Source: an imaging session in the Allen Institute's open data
# Seen early, answered late: inhibitory neurons in the visual cortex of a mouse that outruns its deadline

By the task's own score, this mouse missed almost half of the image changes it was trained to report. Its visual cortex missed almost none. Inhibitory neurons answered each change with a burst, and the burst was larger on the misses than on the successes. The explanation lies largely in the timing of its movements. The animal ran fast, licked only after stopping, and often did not finish stopping and licking before the deadline.

That habit also exposes how the circuit is driven. Several hundred abrupt stops show that most of its inhibitory cells stay active during running and fall back within a fraction of a second when running ends. On top of this shared signal, the cells take turns through each stimulus cycle and carry a precise, stable report of which picture is being shown.

## The circuit and the experiment

Other work divides cortical inhibitory neurons into a few families. Parvalbumin (PV) cells inhibit the cell bodies of excitatory neurons. Somatostatin (SST) cells inhibit their dendrites. VIP cells mainly inhibit SST cells, and so can release excitatory neurons from inhibition. Many interneurons of layer 1 give long-lasting inhibition to the outermost dendrites (Abs et al., 2018, PMC6226614).

Here all inhibitory families were targeted with the calcium indicator jGCaMP8s, so the recording shows them together and cannot name any cell's type. It covers 549 cells in the primary visual cortex of one four-month-old male mouse. They lay in eight planes, from 44 to 304 µm deep, each imaged about 11 times a second. Cells that appeared in two planes were counted once. Activity is given as the percentage change in fluorescence from baseline (ΔF/F).

The mouse was at the last stage of training, with eight familiar natural images. One image flashed for 0.25 s every 0.75 s, with grey in between, until another replaced it. A lick within about three quarters of a second of the change earned water, and an early lick restarted the trial. The task lasted an hour, with five minutes of grey screen on either side. No flashes were omitted.

## Most misses were late answers

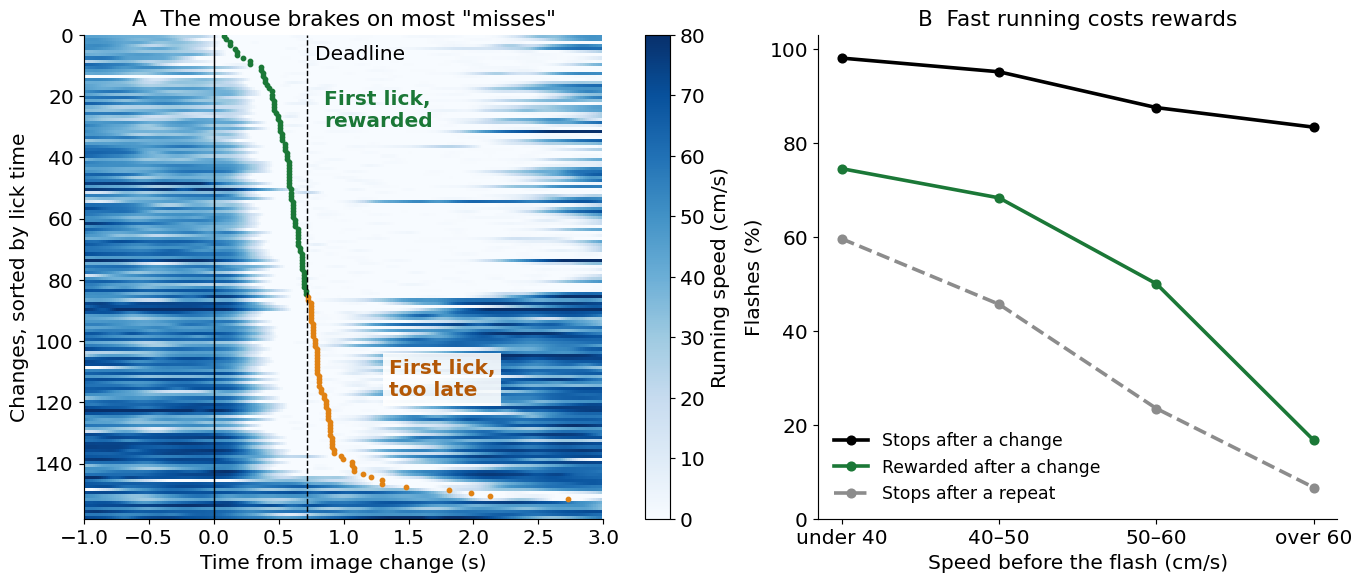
The mouse ran for 81% of the task, and its median speed was 41 cm/s. Running and licking were almost exclusive: 98% of licks came at speeds below 10 cm/s. Mice in this task typically stop to lick (Garrett et al., 2020, PMC7043888), but for this animal the habit was costly.

Of 158 changes, 85 were rewarded and 73 were scored as misses. On 60 of those misses the mouse came to a halt within a second and then licked. Altogether 63 misses (86%) drew a lick within 1.5 s, against about 29% expected from its licking after repeated images at similar speeds. Lick times formed one continuous spread, with the deadline cutting through the middle (panel A).

Speed predicted which side of the deadline a lick fell on. Below 40 cm/s the mouse earned water on 75% of changes, and above 60 cm/s on only 17%. Yet at those high speeds it still stopped for 83% of changes and for just 7% of repeats (panel B). When slow, it stopped for 60% of repeats. Its stops were therefore highly selective in just the state where its score was worst.

The good score at low speed owed much to guessing. Early licks cut short 615 of the 799 trials, and when slow the mouse licked within the deadline after about half of the repeats. On 18 of the 85 rewarded changes its speed had already halved before the new image appeared, against one of the 73 misses.

The cost of speed is probably mechanical. Each extra 10 cm/s delayed the halt by about 60 ms, mostly by lengthening the braking itself. Braking accounts for only about half of the lateness, however. The halt came at 0.45 s on late trials against 0.30 s on rewarded ones, and on 59 of the 60 late trials it still beat the deadline. The interval from halt to lick was also longer on late trials, 0.41 s against 0.25 s, and that interval did not depend on speed.

## Interneurons announce the change whatever the mouse does

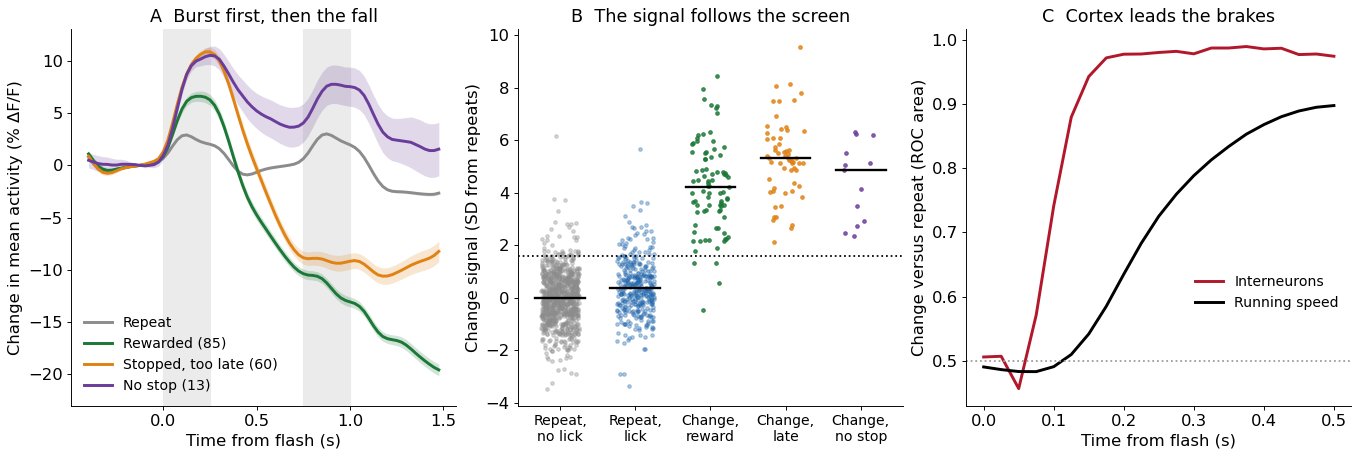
A new image drove 371 cells (68%) more strongly than the same image did as a repeat. Only seven responded less. Averaged over all cells, the response was 7.5% ΔF/F to a change and 2.3% to a repeat. Cells with this enhancement were common at every depth, making up 45% to 79% of each plane. The surrounding tissue brightened too, but just over half of all cells kept the enhancement when its glow was fully subtracted.

The population separated changes from repeats almost perfectly on held-out trials. On a scale where 0.5 is chance and 1 is perfect (the ROC area), it scored 0.99, and 40 randomly chosen cells scored 0.90. The signal reached 0.88 by 125 ms after the image appeared, when running speed still revealed nothing (panel C). Braking became evident at about 0.2 s and the wheel stopped at about 0.36 s. The lick followed at about 0.7 s. Most of the reaction time thus passed after these cells had registered the change.

The signal followed the screen far more closely than the decision (panel B). At a threshold crossed by 5% of ignored repeats, the cells flagged 81 of the 85 rewarded changes and all 60 late ones. They also flagged all 13 changes after which the mouse at most slowed within the first second, so the burst does not require a stop. By contrast, they flagged only 12% of the 351 repeats that drew a mistaken lick. That is little above the 5% floor, so most false alarms came with no change-like burst in these cells.

Release from adaptation is the probable source. Inputs driven by the repeated image weaken, and a new image recruits fresh ones. An explicit comparison with an expected image could look the same, and this session cannot separate the two. In either case, the mouse's errors seem to arise mostly beyond this circuit.

## The burst is larger on misses

One might expect a weak sensory response on failed trials. These cells did the opposite, responding with 9.5% ΔF/F on misses and 5.8% on hits (panel A above). Individually, 153 cells responded more on misses and eight responded more on hits. It would be tempting to conclude that too much inhibition makes the mouse miss.

The movements argue against that conclusion. Before misses the mouse was running faster, at a median of 59 against 43 cm/s. On hits it slowed sooner, sometimes before the image had changed. Allowing for the course of running speed cut the difference from 3.7 to 1.7 percentage points, and left only two cells that individually favoured misses. The small population remainder was still reliable. Allowing instead for lick time and prior speed left no reliable step between rewarded and unrewarded trials, although lick time is itself closely tied to the outcome.

The probable mechanism is the overlap of two signals. The new image pushes the cells up while slowing pulls them down, and an early stop trims the burst. Braking also seems to shift the focus, which alters the size of the difference in single cells. Some contribution from arousal or attention remains possible.

## Every stop withdraws drive from most of the network

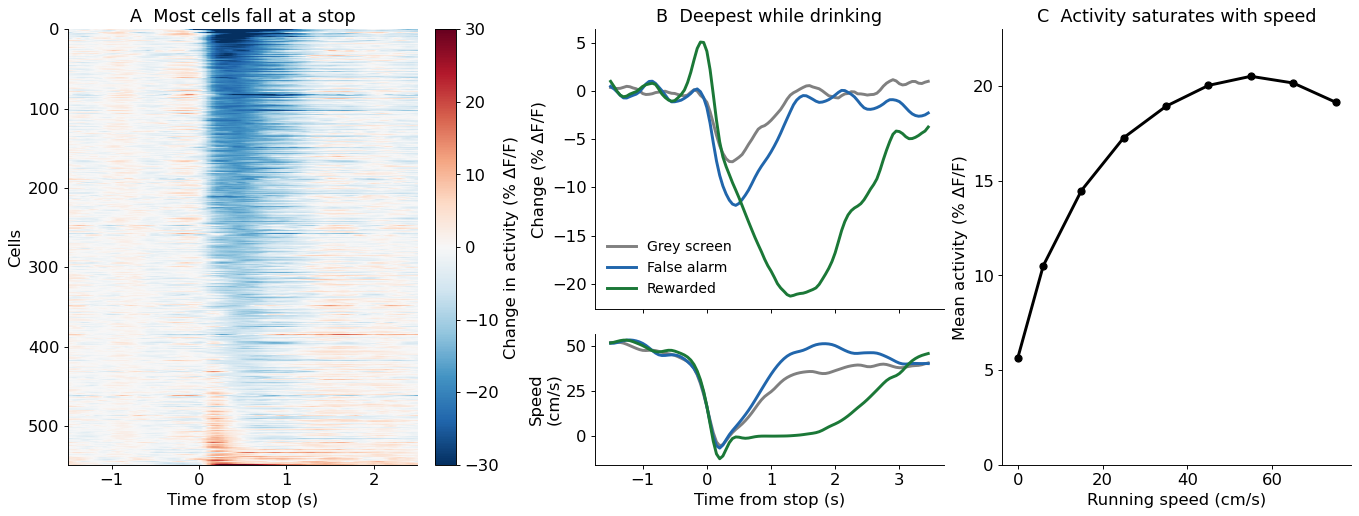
The cleanest view of the movement signal comes from 346 stops made in error, with neither a new image nor water. At these stops 467 cells (85%) lost activity and 48 (9%) gained it. Mean activity fell by 11 percentage points from a running level of 20% ΔF/F.

The fall in fluorescence trailed the wheel. It was half complete about 0.16 s after speed had halved, and about 0.1 s before the typical first lick. Calcium takes time to clear, so firing itself may not have lagged at all. The fall arrived nearly together at all depths, with the planes' median times within about 60 ms of one another. Activity recovered about 0.2 s behind the return of running. Across the task, it rose steeply from standing to moderate speeds and levelled off near 45 cm/s (panel C).

The fall needed no pictures. At 46 stops in front of the plain grey screen, activity fell by 7 points, and largely the same cells fell most (correlation across cells, 0.84). Eight of those stops had no licking, and they too showed a fall.

Movement of the brain contributes to these numbers. Twenty-four cells were visible in two neighbouring planes. They dimmed by 7 points on average in the upper plane and by 19 in the lower, where the fall also came about 0.2 s sooner, as expected if braking shifts the focus slightly. A shift alone should brighten one view as it dims the other, however, and 21 of the 24 dimmed in both. The fall also survived full subtraction of the surrounding tissue's glow in 81% of cells. The shared decline is therefore very likely neural. Its size and timing in any one cell are uncertain, and the brief brightening of a minority may be an artefact.

Other work shows that running raises the activity of VIP, SST and PV cells alike during visual stimulation (Pakan et al., 2016, PMC5030095), and that the effect depends on what is on the screen (Dipoppa et al., 2018, PMC5946730). This session agrees, and shows that the drive is withdrawn within a fraction of a second. A common input that tracks movement or the arousal that goes with it, whether neuromodulatory or relayed through excitatory neurons, is the probable cause.

## Drinking deepens the fall

Rewarded stops brought the deepest of these falls. Between 1 and 1.5 s into a rewarded stop, 509 cells (93%) were below their running level and only eight were above it. Mean activity had dropped by 21 points, to about its baseline (panel B above).

Rewarded stops last longer, which explains part of this. But 27 unrewarded stops that also lasted at least 1.5 s lowered activity by only 14 points. Against those stops, 230 cells were quieter with reward and just one was more active. The pattern across cells was much the same in both cases (correlation 0.87), so drinking seems to intensify the ordinary stopping response.

This is unexpected, because reward activates most VIP cells across the cortex in mice that are learning an auditory task (Szadai et al., 2022, PMC9683790). No comparable wave appeared here, though the sample very likely contains VIP cells. One guess is that a thoroughly expected reward no longer excites them. Another is that a small reward signal is buried under the loss of running drive. The mouse also licked about twice as much when rewarded, and allowing for the number of licks and the length of the stop left no reliable effect of reward. The deeper fall may therefore reflect the act of drinking and not the value of the water.

## Gap cells and flash cells take turns

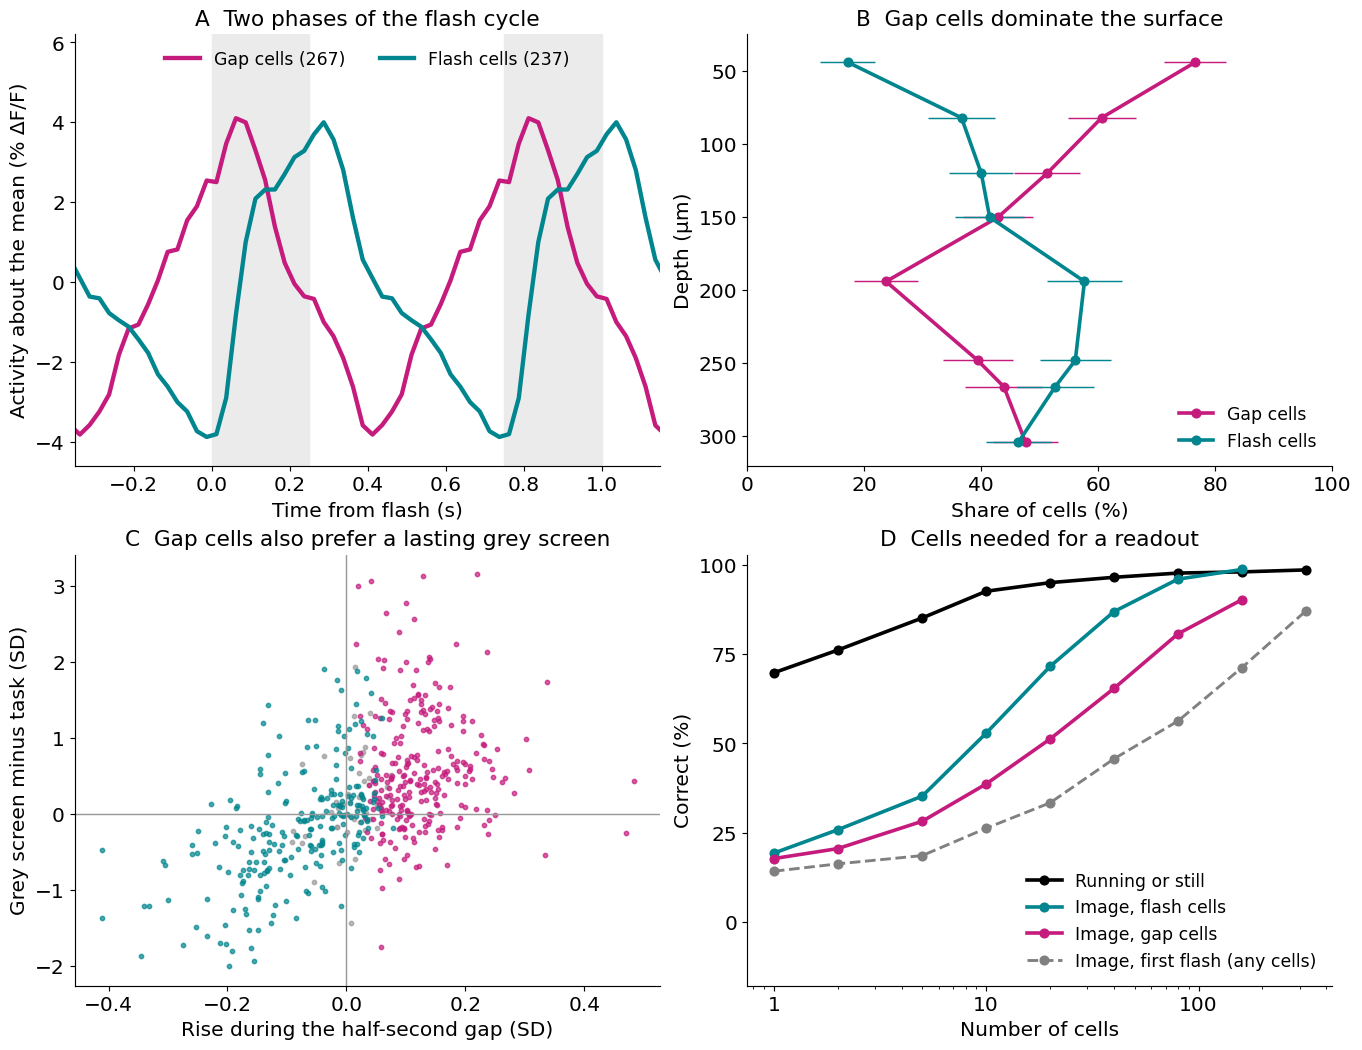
While the mouse ran past repeated images, 96% of cells followed the rhythm of the flashes, but in different phases. In 267 cells (49%), here called gap cells, activity climbed through the grey interval. It peaked about 0.09 s into the next image and then sank to a low at 0.41 s. Another 237 cells (43%), the flash cells, rose only once the image appeared and typically peaked at 0.26 s, as it ended (panel A).

These are two ends of a continuum, and 116 gap cells also showed a rise to the image itself. Each cell nevertheless kept its place in the cycle. Its phase shifted by a median of only 19 ms between the two halves of the task.

Depth mattered. Gap cells made up 77% of the cells at 44 µm, in layer 1, and fell steadily to a third or less at 194 µm. They then recovered to between 39% and 48% in the deepest planes (panel B).

The climb depended on the animal's state. It measured 3.4% ΔF/F during running and 0.7% in the 65 cycles when the mouse stood still, usually licking. The flash cells' response shrank much less, from 4.9% to 3.6%. The mouse's speed itself oscillated with the flashes, by about 6 cm/s, but that does not explain the climb. Gap cells still rose by 2.9% when speed was nearly constant and by 2.7% when the mouse was slowing.

A rise before a predictable image looks like anticipation, but a simpler reading fits. When the task ended and the screen stayed grey, 78% of gap cells became more active during running, against 36% of flash cells. Across all cells, the more a cell climbed in the gap, the more it favoured the lasting grey screen (rank correlation 0.54, panel C), though the link was weak among gap cells alone (about 0.2). The same overall relation held for the grey period before the task. Gap cells therefore probably receive a steady drive from running that each image interrupts, and their climb is the recovery. Without omitted flashes, a learned timing component cannot be excluded.

VIP cells are known to ramp between familiar images and to be suppressed when the images appear (Garrett et al., 2020). Many gap cells may be VIP cells, and many flash cells may be SST or PV cells, but these are guesses. The abundance of gap cells in layer 1 suggests that the pattern extends to other families. Those cells are most active just as each image arrives, although their long-lasting inhibition may smooth out the rhythm in the dendrites they contact.

## The image code is distributed and stable

Despite their shared movement signal, the cells distinguished the pictures. In 353 cells (64%), the rise evoked by a flash depended on which image was shown. Tuning was broad. A typical selective flash cell gave more than half its best response to four of the eight images.

Together the cells identified a repeated image on 99% of held-out flashes, where chance is 12.5%. Forty random cells reached 77%, and 80 reached about 90%. Forty flash cells did better than 40 gap cells, at 87% against 66% (panel D). Even layer 1 was informative, with 40 of its cells reaching 80%. Movement, a two-way choice with chance at 50%, took fewer cells to read: ten told running from standing 93% of the time. The code did depend somewhat on state. A readout built only on running periods fell to 77% when the mouse stood still, with most errors made as it drank just after a change.

Part of this accuracy reflects calcium building up over repeats, and the image could be read almost as well during the grey gaps. From the rise to the first flash of a new image alone, 40 cells scored 46% and the whole population 92%. The lingering signal can even imitate memory. On a change, the overall fluorescence pattern still matched the old image 96% of the time, whereas newly arising calcium events matched the new image 95% of the time. The old pattern faded smoothly, halving in about a second. Slow calcium decay is the simplest explanation, with no need for a stored picture.

Preferences changed little over the hour. Among selective cells, the profile of responses to the eight images correlated at a median of 0.71 between early and late trials. Interleaved trials, which reveal noise without drift, gave 0.73. The single best image stayed the same in only 46% of cells, but interleaved trials gave 47%, so most apparent switching is noise among near ties. Sustained activity levels drifted a little more, with correlations of 0.84 against 0.92. Even so, a readout built on the first 15 minutes was 95% correct in the last 15.

Each interneuron probably pools a fixed, slightly biased sample of nearby excitatory cells. That would give broad tuning in single cells and a precise code in the population.

## What the session suggests

In this one mouse, the overall level of inhibitory activity rose and fell with running. The flashes passed activity back and forth between gap cells and flash cells, and a new image recruited most of the network at once. Excitatory cells were not recorded, so the net effect on cortical output is unknown. What is clear is that the change was represented here early and on nearly every trial. Whether it earned water depended largely on how soon the mouse stopped and licked, sometimes with the head start of a guess.

